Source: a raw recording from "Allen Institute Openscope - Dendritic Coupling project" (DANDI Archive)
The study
The authors image two depths of mouse visual cortex at once to ask whether coupling between apical dendrites and cell bodies depends on how well visual input matches predictions. Mice were habituated to Gabor sequences and natural movies, whose patterns were later violated.

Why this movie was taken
It is one excerpt of many recordings, not chosen for its content, and may be uneventful. Awake head-fixed male mouse 656228 (Cux2-CreERT2;Camk2a-tTA;Ai93, 105 days old), lateromedial visual area; GCaMP6f in layer 2/3 pyramidal neurons brightens as calcium rises with activity. Left: nominal 48 µm, aimed at apical dendrites (may include upper somata). Right: nominal 150 µm, aimed at cell bodies. A bright cell can ghost at the same spot in the other panel. Stimuli: 'worms' reversed then forward 0.7-9.7 s; 'Touch of Evil' reversed then forward 10.7-19.7 s; 'worms' forward then reversed 20.7-29.7 s; 'Touch of Evil' reversed 30.7-39.8 s; 'flower' reversed 40.8-49.8 s; about 1 s blank between. Running speed is about zero throughout. Clip 0-50.11 s, 160 frames, each averaging three 9.5 Hz frames, so fast events are blurred. Motion-corrected and denoised by the authors; fixed contrast set separately per panel, gamma 0.7; shrunk; scale not recorded.

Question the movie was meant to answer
Does fluorescence change in either plane during forward or reversed movies, where and when, and do the two planes change together?

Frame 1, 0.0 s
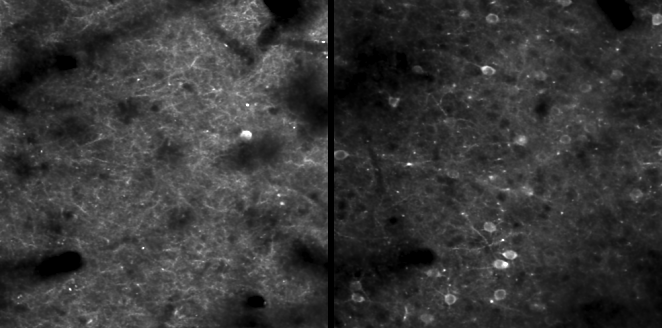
Layer 2/3 pyramidal neurons in a higher visual area (lateromedial) are being sampled at two levels. Their cell bodies lie in the deeper plane, and the shallow plane holds a dense mesh of fine processes, mostly apical tufts that cannot be traced here to individual somata. In other work, feedforward input is weighted toward basal and proximal dendrites, while many feedback axons end on tufts in layer 1. Spikes can also travel back into the tuft, so the compartments may be coupled or act separately. Reversing familiar movies tests whether violated predictions shift that balance.

Calcium entering through voltage-gated channels and NMDA receptors brightens GCaMP6f. The sensor is largely kept out of the nucleus, so many somata appear as rings around a dim centre. Blood vessels carry no sensor and leave dark gaps; one large gap recurs in both planes, probably a descending vessel.

The first movie has not yet started, and the mouse is still. Most somata are dim, but two neighbours beside that vessel are bright, as is one compact body in the shallow plane, perhaps an upper soma. A single frame cannot separate ongoing firing from high sensor expression or raised resting calcium, so this frame serves as the reference for later changes.

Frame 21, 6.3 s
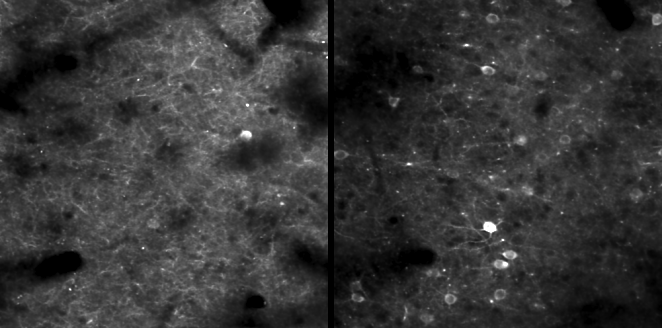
Single pyramidal neurons are firing in brief, sparse episodes while most neighbours stay at baseline. At 3.8-4.1 s, one diffuse soma on the deep plane's far side brightens along with several dendrite segments, some aligned toward it and probably its own. One member of the bright pair flares with it, and both have largely faded by 5.0 s. At the same moment a few small spots light in the shallow plane. None lies over an active soma, so they are not ghosts; they could be sparse tuft branches of one of these cells, although no connection is visible.

At 5.0 s the soma just above the bright pair flares, and by 5.4 s its proximal dendrites are lit out to fine branches. Calcium throughout the cell suggests a spike burst propagating back from the soma, although local dendritic spikes could contribute. By 6.3 s the dendrites have dimmed while the soma still sits at the display limit.

A faint round spot in the shallow plane matches this soma's position and timing, so it is probably a ghost. Because it is not clipped, it shows that somatic calcium has already fallen by about two thirds from 5.7 to 6.3 s; the dendrites fall faster still, as expected for thin branches with a large membrane area for their volume. The tufts show no clear response matching this flare. One flare during the first 'worms' pair cannot establish direction selectivity.

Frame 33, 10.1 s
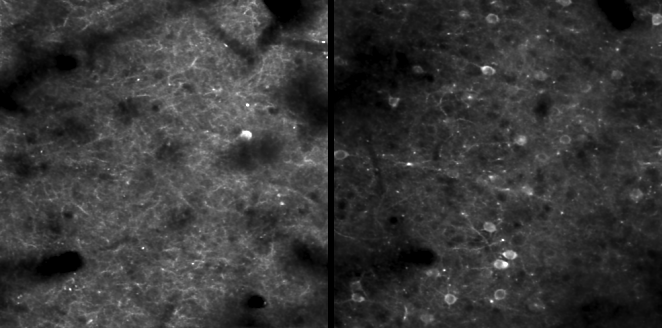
The neuron that flared fires again and then recovers. Its soma stays at the display limit through 7.9 s, drops sharply by 8.2 s, and by 8.8 s again shows a ring around a dim nucleus. The unclipped ghost in the shallow plane shows what clipping hides: somatic calcium, already falling at 6.3 s, rises afresh at 6.6 s and then declines steadily, and the proximal dendrites relight at 6.6 s too. The apparent plateau is therefore at least two bursts, not one sustained calcium load. Some thin processes below the soma remain visible at 10.1 s, so part of that arbor may belong to another cell.

At 9.1-9.5 s a different far-side soma, lying away from the one active at 4.1 s, brightens briefly and has mostly faded by 10.1 s. It is active once, near the end of 'worms', which gives no evidence of direction preference.

In the shallow plane, one short process and a spot near it brighten at 7.2-7.6 s, and several scattered puncta brighten from 9.5 s into the blank. They could be local events or fragments of tufts; no deep soma flares with the later group except the far-side cell, and the wider mesh shows no rise.

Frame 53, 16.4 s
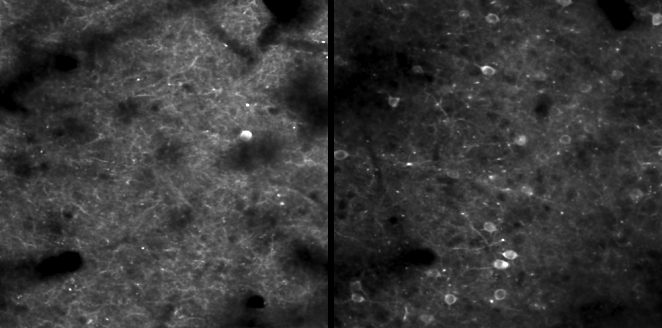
Around the start of reversed 'Touch of Evil', two pyramidal neurons are briefly active while most of the population stays quiet. A ring-shaped soma in the deep plane begins to brighten at 10.4 s, still in the blank, peaks at 10.7 s, and is near baseline by 11.3 s. Its spiking started before the movie could have driven it, so this is not a response to the onset; it may follow the end of 'worms' or be spontaneous. At 13.9-14.2 s, a small triangular soma flares, and it is almost back to baseline by 15.4 s, as expected for a short spike burst followed by calcium clearance.

In the shallow plane, a few small spots also brighten at 14.2 s. They are away from that soma's position, so they are not its ghost. They could be its tuft branches or belong to other cells; the shared timing alone does not show coupling.

At 15.4 s, a few deep-plane puncta flash without a nearby soma brightening, probably as cut dendrites, spines or boutons, and separate spots light in the shallow plane at 15.4-15.8 s. This is close to the presumed reversed-to-forward switch. The background mesh rises by about 5% in both planes, not far outside its usual swings, and no new group of somata joins in. The bright pair barely changes in this interval.

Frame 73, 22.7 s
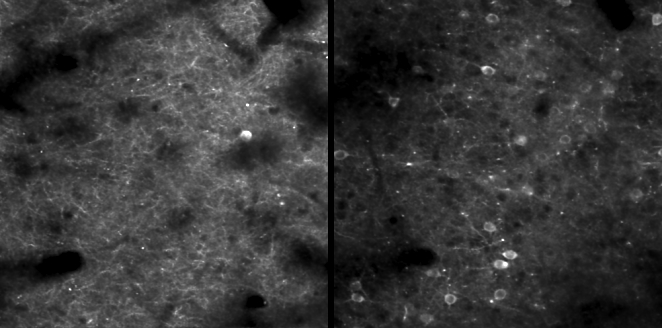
Late in the forward 'Touch of Evil', a bright-pair neuron fires and apical branches then become active in the shallow plane. At 18.3-18.6 s, a process at the tissue edge lights briefly. At 18.9 s one member of the bright pair flares, and as it fades, several separate shallow segments brighten together at 19.2 s and peak at 19.5 s, one near the large vessel and others scattered farther along the near side. Nearly all have faded by 20.2 s, while the surrounding mesh stays steady.

Such simultaneous calcium entry probably marks one neuron's tuft entering and leaving the plane, driven by a back-propagating burst or a dendritic spike, although several cells could contribute. The pattern does not overlie the flaring soma, so it is not a ghost. The bright-pair cell is a candidate parent, but the tuft peaks about 0.6 s after the soma, longer than spike propagation needs. Either a later dendritic event followed the somatic burst, or the tuft belongs to another cell, perhaps outside the imaged plane. The same soma flared at 4.1 s without these branches.

After 'worms' restarts, one compact deep spot flashes at 21.1-21.7 s, brightest at 21.4 s, and a few far-side somata are slightly brighter at 22.7 s. That change is too weak to call a forward response, and the tufts show no matching rise.

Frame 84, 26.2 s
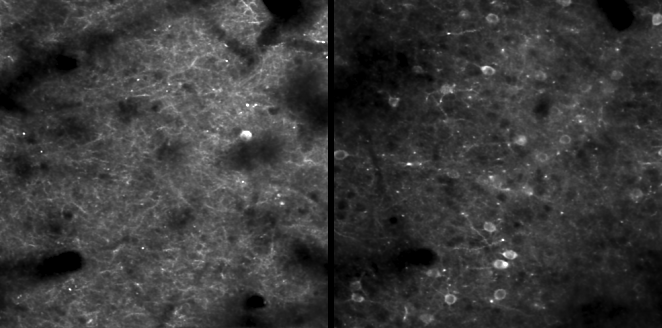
From 25.8 s, about 0.6 s after the presumed switch from forward to reversed 'worms', neurons become active at both depths. In the deep plane, a previously inconspicuous soma brightens at 25.8 s with processes reaching away from it, which suggests a spike burst invading its dendrites; by 26.2 s a separate dendrite segment, another soma and scattered puncta light too. In the shallow plane, branches between the vessels and several spots elsewhere brighten. They do not lie over the first active soma, which argues against its ghost.

The diffuse mesh also begins to brighten, by roughly 6-7% in both planes at 26.2 s without any shift of the tissue, so this is a shared rise in many fine processes as well as a few cells. The branches cannot be assigned to any soma. Common visual or feedback input could drive different cells together. The deep plane was quiet at 25.5 s, which fits a response to the switch, but a few shallow spots were already lit then. The only nonzero wheel reading, about -1 cm/s averaged over 25.0-27.5 s, covers this moment, so a small movement or arousal is a live alternative.

Earlier events stayed within one plane: shallow branches above the large vessel were active at 23.3-24.0 s, and one deep soma brightened briefly at 24.6 s.

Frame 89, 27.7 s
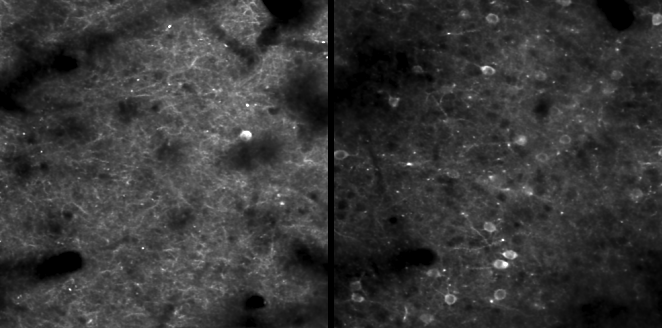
The response spreads as a diffuse rise in fine processes while individual cells fire in short, staggered events. The background mesh peaks at 26.8 s, about a tenth brighter in both planes and in all parts of the field, and is back near baseline by 27.7 s. In other work such neuropil signals report pooled axons and dendrites and are coherent over at least 200 µm [PMC5519560]; light shared between planes may add to the match here.

The deep soma active at 26.2 s, along with its processes, has largely dimmed by 26.5 s, as two others brighten: a compact, probably somatic body flares strongly and a ring-shaped soma more weakly. Both fall steeply by 26.8 s, consistent with brief spiking followed by calcium clearance. A far-side dendrite stays bright until about 27.4 s. Beside another soma, a punctum and a short process peak near 27.1 s while that soma barely changes, so the process could be locally active or belong to another cell.

In the shallow plane, branches between the vessels stay lit from 26.2 to 27.4 s, and further spots peak at 26.8-27.1 s, so activity at the two depths overlapped for more than a second without a matched pair. By 27.7 s most cells are near baseline although reversed 'worms' is presumably continuing, which fits a transient response but does not identify its trigger; a slight movement remains possible.

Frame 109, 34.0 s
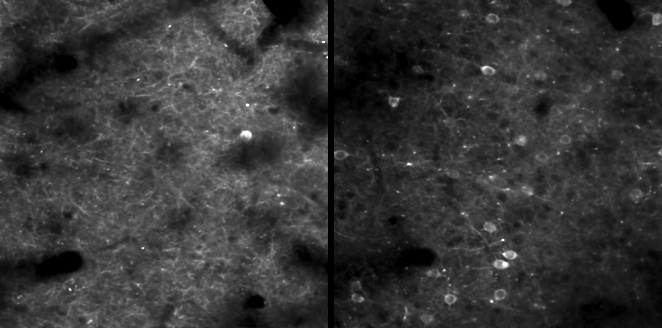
After a quiet second near the end of reversed 'worms', pyramidal neurons fire one at a time around the blank, with no matching rise in the tufts. At 29.9 s, a near-side soma brightens moderately and two puncta flash elsewhere in the deep plane. At 30.3 s, in the blank, a previously faint, ring-shaped soma starts to brighten; it is at the display limit by 30.6-30.9 s and nearly at baseline by 31.8 s, when a small far-side soma brightens before fading by 33.1 s. A steep rise and quick fall fit a short spike burst, and no bright dendrites are visible around these cells.

The ring-shaped soma is the one that fired around 10.4-11.0 s. Both times it began in a blank following 'worms', before reversed 'Touch of Evil' could have driven it, so an onset response does not explain it. It stayed dark in the blank near 20 s, after a different movie. A response to the end of 'worms' is possible, but two events cannot separate this from spontaneous firing.

At 33.7-34.4 s, the triangular soma that flared at 14.2 s is modestly brighter. Both events come about 3 s after reversed 'Touch of Evil' began, which could mark a preferred moment of that movie, though two events of unequal size are weak evidence. The steady shallow branches suggest that somatic bursts need not produce detectable tuft calcium in the sampled plane, though their own tufts may lie outside it.

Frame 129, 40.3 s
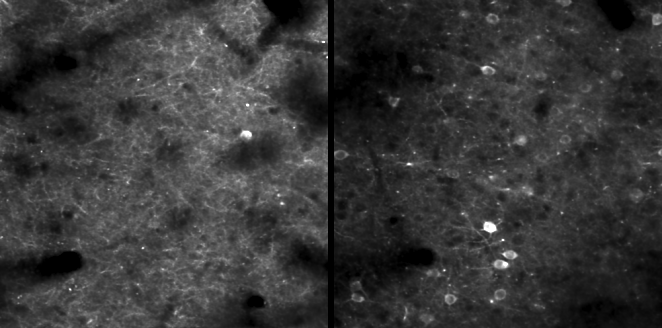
The pyramidal neuron just above the bright pair, which flared at 5.0-7.9 s, is firing strongly again, this time around the end of reversed 'Touch of Evil'. Its proximal branches and soma are both at rest at 38.1-38.8 s. The soma starts to rise at 39.4 s, with the branches only slightly brighter, and by 39.7 s both are fully lit. The branches peak then and are back near baseline by 40.3 s, in the blank, while the soma is still near the display limit. Its unclipped ghost in the shallow plane has by then lost most of its rise, so the burst itself is already over. The soma and branches rise together within the time resolution, as expected for a spike burst invading proximal dendrites, and nothing shows that the dendrites led. Because the rise began before the blank, a pure offset response is unlikely, and its earlier flare during 'worms' argues against tuning to one movie.

Earlier, the ring-shaped soma that fired at 30.3-31.2 s flares again at 36.2-36.6 s and is near baseline by 37.2 s, fitting another short spike burst. At 37.8 s another, far-side body flashes with small spots beside it. The triangular soma dims gradually. The tuft mesh shows no clear matching rise, so detectable coupling between depths is again absent for these cells, although their tufts may lie outside the shallow plane.

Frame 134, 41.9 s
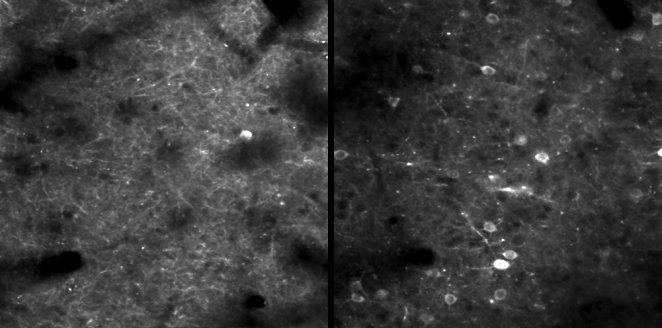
Several deep-plane pyramidal neurons start firing almost together about a second after reversed 'flower' begins, while the neuron that flared at 39.7-40.3 s recovers toward its ring-shaped baseline after a small rebound at 41.3 s. A ring-shaped soma starts to brighten at 41.6 s and is intense by 41.9 s, when an edge soma, one member of the bright pair and an elongated process with a thin branch also flare. Visual latency plus GCaMP6f rise time should take only a few hundred milliseconds, so this delay may favour something in the movie's content over its onset. The ring-shaped soma, however, has also fired in blanks and during other movies, so a shared arousal input remains possible.

The bright-pair cell is the member that had not flared earlier, and it shows again that high baseline fluorescence does not rule out bursting. As it flares, an oblique dendrite running past the dimming soma brightens, so some branches earlier assigned to that soma probably belong to this cell.

No discrete tuft branches match these cells; the shallow spot over the ring-shaped soma is probably its ghost. The diffuse mesh does brighten, by about a tenth in the deep plane and about half as much in the shallow one. The sharp firing is therefore among deep-plane cells, with a weaker, spread-out rise shared by both depths.

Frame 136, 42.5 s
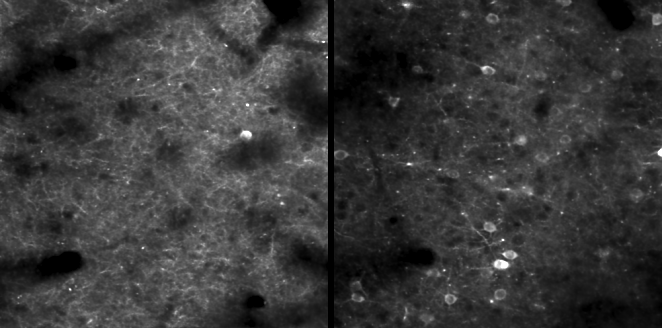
The near-synchronous burst is already ending, although reversed 'flower' continues, so these pyramidal neurons signalled a brief moment rather than firing throughout the movie. The ring-shaped soma that was intense at 41.9 s drops steeply by 42.2 s and is a faint ring by 42.5 s, as expected when spiking stops and pumps and buffers clear calcium. The elongated process fades more gradually, and the oblique dendrite dims while the bright-pair soma beside it stays near the display limit; fast clearance from thin branches would explain this, but clipping may hide somatic decay. The edge soma also remains bright, perhaps still firing.

A diffuse near-side patch peaks at 42.2 s and is fading by 42.5 s, when a process lights at the deep plane's far edge. The patch lacks a clear ring, so it may be a grazed soma or clustered dendrites.

In the shallow plane, a faint glow over the ring-shaped soma's position fades with it, probably a ghost. No separate tuft response is clear.

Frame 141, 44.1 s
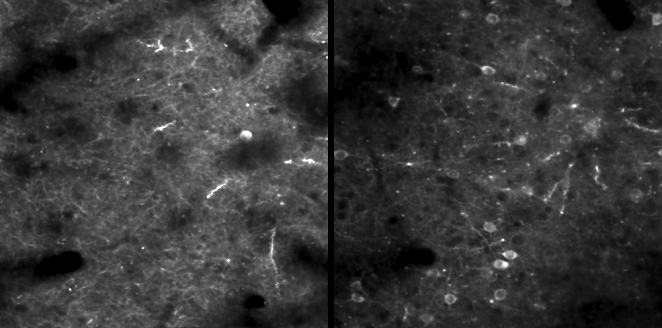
Dendrites at both depths suddenly load with calcium together, about three seconds into reversed 'flower', after the earlier burst has subsided. The bright-pair and edge somata dim by 43.2 s while a soma just beside the pair flares at 42.9-43.2 s. A separate set of shallow branches, between the vessels and elsewhere, brightens at 43.2-43.5 s as that soma fades, so the tissue is not quiet beforehand; these branches may or may not be its tuft.

Then at 43.8 s new rough-edged, probably spiny segments light across the shallow plane while a forked dendrite, a kinked one and others light in the deep plane. All are about twice as bright at 44.1 s. The two patterns do not overlie each other, so ghosting cannot explain them.

The deep branches lie around a diffuse, soma-sized patch that brightens mainly at 44.1 s. My guess is that this is a grazed soma, with its basal or oblique dendrites in the deep plane and its tuft above. A back-propagating burst, perhaps joined by dendritic spikes, could fill such a tree. The patch's lag could reflect slower somatic loading or defocus, and does not show that spikes began in dendrites.

This is the strongest cross-depth event so far, though several co-active cells remain possible. The surrounding mesh stays steady, so this is not a general tuft response.

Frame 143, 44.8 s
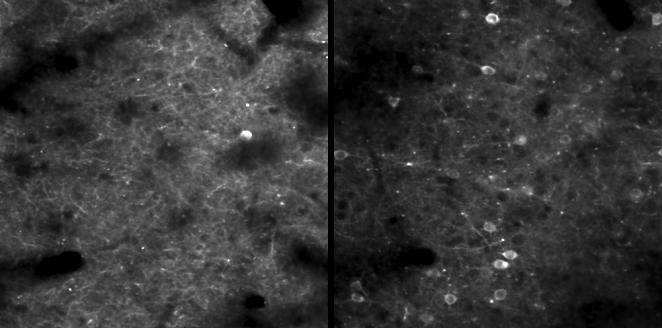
The event that loaded dendrites at both depths is ending as abruptly as it began. Shallow segments and deep branches have roughly halved by 44.4 s and are nearly gone by 44.8 s. Matched rise and decay fit one neuron's tree, or tightly co-active cells, receiving a single brief burst with no sustained dendritic plateau; calcium then unbinds from GCaMP6f and is pumped out. The diffuse patch stays bright at 44.4 s, when the branches around it have already dimmed, and fades afterward. Its late rise and late fall suit a soma's larger volume, which modestly supports the grazed-soma guess without tracing a connection.

Meanwhile another pyramidal neuron takes over: a ring-shaped soma near the deep plane's edge brightens at 44.4 s and more by 44.8 s, probably from renewed spiking. No tuft segment rises with it, so detectable cross-depth activity remains specific to particular events, even within reversed 'flower'.

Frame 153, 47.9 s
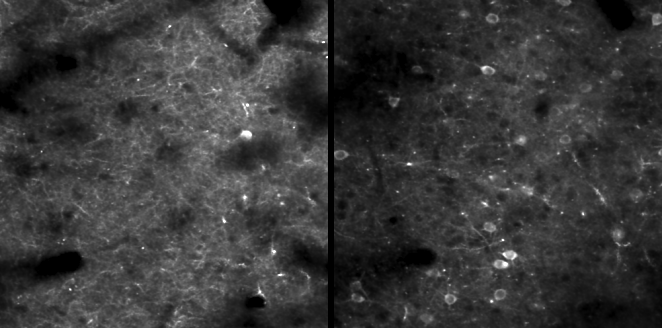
Dendrites at both depths fill with calcium together again, about seven seconds into reversed 'flower', and this time the neuron can be recognised. At 47.9 s, rough-edged, probably spiny segments light in the deep plane, some lined up toward a diffuse, soma-sized body with a short curved process beneath it, while scattered branches light along one side of the shallow plane. The two patterns do not overlie each other, so ghosting is unlikely. The body and its deep segments are the ones that lit at 4.1 s, and some shallow spots recur in the same places, which strengthens the case that they belong to one tree.

Somatic and deep dendritic calcium rise about as much as at 4.1 s, yet the shallow pattern is roughly four times stronger overall, and some of its branches were nearly dark then. Tuft recruitment may therefore vary for similar somatic calcium, or other co-active cells supply the extra branches; a deep punctum absent at 4.1 s also lights now. In layer 5 neurons of V1, at least 40% of somatic transients fade toward the tuft [PMC6974354].

The body had also brightened at 45.4-45.7 s, to about a third of its present peak, and faded afterward. Its deep dendrites rose only about 15% as much as now and most tuft spots stayed dark, which fits a few spikes spreading weakly. One bright-pair neuron is starting to rise as well.

The edge soma bright at 44.8 s was back to a dim ring by 45.4 s, so its firing was brief.

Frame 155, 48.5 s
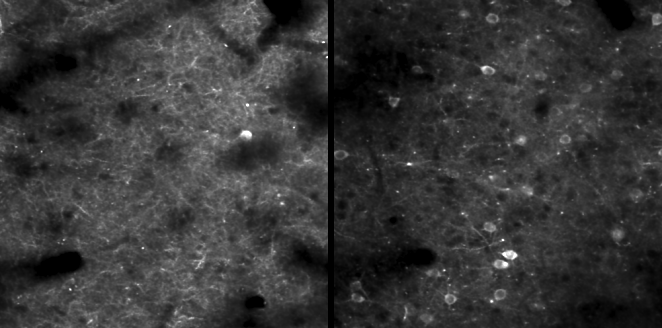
The second cross-depth event in 'flower' ends as briefly as the first. Deep dendritic segments are already dimmer at 48.2 s and almost gone by 48.5 s, and the scattered shallow branches fade over the same period, so calcium entry has stopped at both depths. The diffuse body with the curved process is brighter still at 48.2 s before dimming. That repeats the dendrite-then-soma lag seen at 44.1-44.8 s, and at 3.8-4.4 s in this same neuron, and supports a grazed soma with its own branches, though it does not show where the spikes began.

One member of the bright pair, already rising at 47.9 s, flares at 48.2 s and has partly recovered by 48.5 s, its dim nucleus visible again. It is the member that flared alongside the diffuse body at 4.1 s and alone at 18.9 s. The oblique dendrite beside it barely changes, so that branch probably belongs to its neighbour.

At 48.2-48.5 s, a small cluster of shallow branches brightens modestly. These are among the branches that lit at 19.2-19.5 s, again just after this bright-pair soma flared, which makes it a candidate parent. The pairing has now occurred twice, but at 4.1 s the soma fired without them, so the link is suggestive, not traced.

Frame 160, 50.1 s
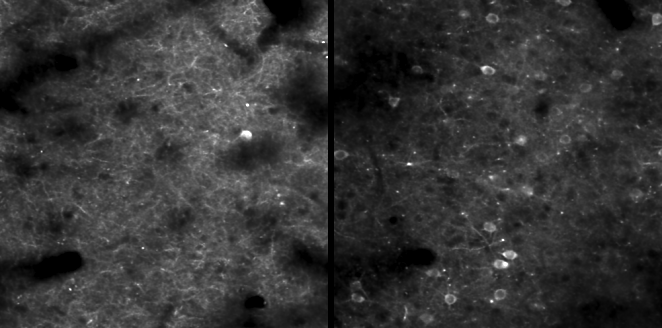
Layer 2/3 returns to rest as reversed 'flower' ends, and no new burst follows at either depth. The diffuse body with the curved process fades stepwise from 48.5 s and is barely visible by 49.5 s, long after its presumed dendrites went dark, as expected if spiking has stopped and a soma-sized volume is clearing its calcium. The bright-pair neuron settles by about 49.2 s to its usual high baseline, and a ring-shaped soma dims slightly. The small shallow branch cluster fades over roughly the same second, so that tuft event was also brief. The blank has lasted only about 0.3 s, too short to exclude an offset response.

Across the clip, activity was sparse. Events at both depths came near 4.1, 26.2, 44.1 and 47.9 s, in presumed reversed segments, but a tuft also followed a bright-pair burst at 18.9-19.5 s, in presumed forward footage. Cross-depth activity is therefore not confined to reversal. Reversed footage also filled over twice as much time as forward footage, 'flower' never ran forward, and no shallow branch was traced to a deep soma, so nothing here tests prediction-dependent coupling.

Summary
Layer 2/3 pyramidal neurons in this higher visual area work sparsely: each stays quiet, then fires a brief burst that loads it with calcium, which pumps and buffers clear within a second or two. Known inputs differ by compartment, with much feedback reaching apical tufts, so dendrites and somata can act together or apart. Both occurred here, as far as the sampled planes show. Somata flared without clear tuft partners at 5.0-8.2, 30.3-31.2 and 39.4-41.0 s, the first and last being the same neuron. Several deep cells burst nearly together at 41.9 s, with only a diffuse rise above. Separate dendrites in both planes filled and emptied together most strikingly at 43.8-44.4 and 47.9 s during reversed 'flower'. The 47.9 s neuron had already fired at 4.1 s, with the same deep dendrites but a much weaker tuft signal. Shallow branches lit at 19.2-19.5 s, just after one bright-pair soma flared, and some relit at 48.5 s after it flared again. By 50.1 s the tissue was near its starting state, with a few cells, including the bright pair, keeping a high baseline.

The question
The movie answers this partly. Fluorescence clearly changes in both planes, during forward and reversed footage, mostly as brief events in single somata or dendrite segments. The planes sometimes change together: 44.1 s is the best example, 47.9 s next, with 4.1 and 18.9-19.5 s weaker. The patterns do not overlie each other, which argues against ghosting. The background mesh also fluctuates in step at both depths, rising by about a tenth in both planes near 26.8 s and less evenly at 41.9 s; similar shared swings occur in other recordings in this dataset without reversed movies, and light shared between planes may contribute. Near 26.8 s a slight wheel movement was logged. Joint events fell mostly in presumed reversed segments, but the one at 18.9-19.5 s was in forward footage, reversed footage ran over twice as long, 'flower' never ran forward, and each sequence appeared once. Without traced connections, shared timing does not establish coupling within neurons or its dependence on prediction.

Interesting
First, one diffuse soma and its deep dendrites rose about equally at 4.1 and 47.9 s, yet the shallow pattern was about four times stronger the second time. Tuft recruitment may vary for similar somatic calcium, or other cells may add branches. In layer 5 of V1, at least 40% of somatic transients fade toward the tuft [PMC6974354]. The recurrence is fairly certain, its cause is not; sparse labelling with volumetric imaging would test it.

Second, dendrites rose and fell before their presumed somata at 3.8-4.4, 43.8-44.8 and 47.9-48.5 s. Volume-dependent calcium kinetics are the likelier cause, though dendritic initiation is possible. The lag is fairly certain, its cause is not. Voltage imaging of soma and dendrite in one traced cell would show which leads.

Third, the bright pair kept high fluorescence throughout, yet one member flared at 4.1, 18.9 and 48.2 s and the other at 41.9 s. High expression or raised resting calcium fits; the bursts are fairly certain, the cause of the baseline is not. The first member's last two bursts each preceded activity in the same shallow branches by about 0.3-0.6 s, an order opposite to the second point and still only suggestive. A co-expressed calcium-insensitive fluorophore, or lifetime imaging of a calcium sensor, could explain the baseline; tracing the cell would test the link.

